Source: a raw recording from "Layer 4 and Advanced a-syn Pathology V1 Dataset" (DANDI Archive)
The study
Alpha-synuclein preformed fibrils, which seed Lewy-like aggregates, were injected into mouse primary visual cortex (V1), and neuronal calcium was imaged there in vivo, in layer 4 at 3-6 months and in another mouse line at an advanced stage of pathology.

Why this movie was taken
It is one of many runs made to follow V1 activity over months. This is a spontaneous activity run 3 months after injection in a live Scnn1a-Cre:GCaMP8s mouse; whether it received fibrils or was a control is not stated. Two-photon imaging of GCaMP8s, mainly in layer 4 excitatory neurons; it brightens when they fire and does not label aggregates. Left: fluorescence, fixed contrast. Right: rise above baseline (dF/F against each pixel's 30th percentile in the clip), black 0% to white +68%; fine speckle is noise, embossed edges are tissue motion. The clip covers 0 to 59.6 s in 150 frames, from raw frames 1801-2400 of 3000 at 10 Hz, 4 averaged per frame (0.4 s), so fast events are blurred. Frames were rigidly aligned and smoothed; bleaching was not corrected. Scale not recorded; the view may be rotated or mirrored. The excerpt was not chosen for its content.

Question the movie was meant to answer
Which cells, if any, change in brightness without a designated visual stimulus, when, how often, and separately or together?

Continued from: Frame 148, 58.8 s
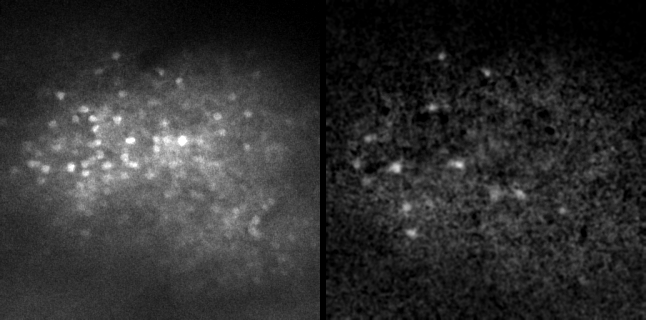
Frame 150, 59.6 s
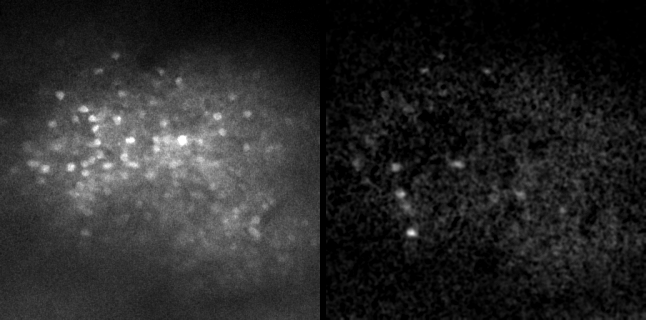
The broad rise ends, but two layer 4 neurons below the dense cluster fire late. By 59.2 s the haze has collapsed to near baseline in the patch and surroundings, within the 0.4 s that GCaMP8s needs to decay, and the somata that looked dark blend back in because the light around them is gone; this fits shared activity stopping. Faint haze is back at 59.6 s, mainly in the patch's far and lower parts, too weak and brief to call a new broad rise.

The two neurons at the cluster's lower side and the top-edge cell dim gradually, consistent with calcium clearance, and the spots below the central soma weaken, though one lingers at 59.6 s. Meanwhile the isolated neuron below the cluster persists through the haze's fall and then becomes the strongest signal, so it was probably firing rather than merely unmasked, as I had left open. Nearer the cluster, the lower-side neuron seen at 36.0 and 41.6 s, absent at 59.2 s, is clear at 59.6 s beside a fading neighbour, probably new spiking, though the clip ends before its persistence can be checked.

Across this minute, neurons fire in changing, overlapping subsets, often during broad rises but not in lockstep.

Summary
Layer 4 excitatory neurons receive thalamic visual input and excite one another. Spikes admit calcium, GCaMP8s brightens, and clearance dims it. Without a designated stimulus, ongoing drive and behavioural state probably set who fires.

Activity began sparsely (0.0 s), then alternated between quieter spells and nine strong broad rises, peaking near 1.2, 6.4, 11.6, 17.6, 25.6, 31.6, 36.8, 40.8 and 57.2 s at about 30-45% above the quiet level; weaker ones came at 34.0, 46.0, 48.8 and 51.2 s. Each rise carried a changing, staggered subset of neurons: several below the cluster and lower in the patch at 11.6 s, one dominant cluster-edge neuron at 25.6 s, the most cells together at 18.8 s and the strongest haze at 40.8 s. Some cells fired outside broad rises, as at 9.6 s, and the network was quietest near 44.4 s. Two neurons fired late at 59.6 s.

Broad rises are probably mostly shared activity in axons, dendrites and out-of-focus cells. Nearly all somata gain light during them, including most that look dark in dF/F because they are already bright. Small displacements also occur, clearest at 40.4 s.

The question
Partly answered. Dozens of somata are visible, but few are strongly elevated at any moment. Compact neurons outlasting or exceeding the haze are the best evidence of firing (1.6, 7.2, 12.0, 27.2, 32.8, 42.0 and 59.6 s). Of 119 compact sites followed, 105 rose at least 25% above their surroundings, 47 of them once and the rest in two or more bouts, lasting from one frame to several seconds. Neurons overlap more than chance: up to 19 sites were active together (18.8 s), against 12 expected at most when each site's timing was shuffled. Yet onsets and declines differ, and some fire alone. Residual neuropil light, small displacements, 0.4 s averaging and absent behavioural records keep the counts approximate and leave spike synchrony unproven. Nothing here shows an effect of alpha-synuclein.

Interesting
1. Certain neurons recur. The flank neuron bright at 0.0 s is bright again at 19.6 s, the far neuron at 1.2 s again at 19.2 s, one at the cluster's lower edge at 11.6, 18.4 and 25.2 s, and another nearby at 36.0, 41.6 and 59.6 s. They could be more excitable or share inputs. High confidence in the recurrence, low in its cause. Test: extract motion-corrected traces from the whole run and compare participation with shuffled data across sessions.

2. The haze is shared far more than somatic firing. In other mice, V1 neuropil fluctuations are also more strongly correlated than cells (PMC5519560). Residual in-plane displacement stayed under one pixel and did not track the haze, so motion alone is unlikely. High confidence that light is added across the tissue, moderate that it is neuropil, low in its drive. Test: record running and pupil, add a calcium-insensitive red marker, and compare with a soma-targeted indicator.

3. Some neurons hold a plateau before fading (from 12.0 and 19.2 s), whereas GCaMP8s halved in a median of about 0.14 s after visual stimulation in V1 (PMC10060165). Sustained, tapering firing is likeliest; slow calcium clearance or indicator buffering is possible. Moderate confidence. Test: combine cell-attached recording with faster imaging, then compare fibril-injected and control mice.

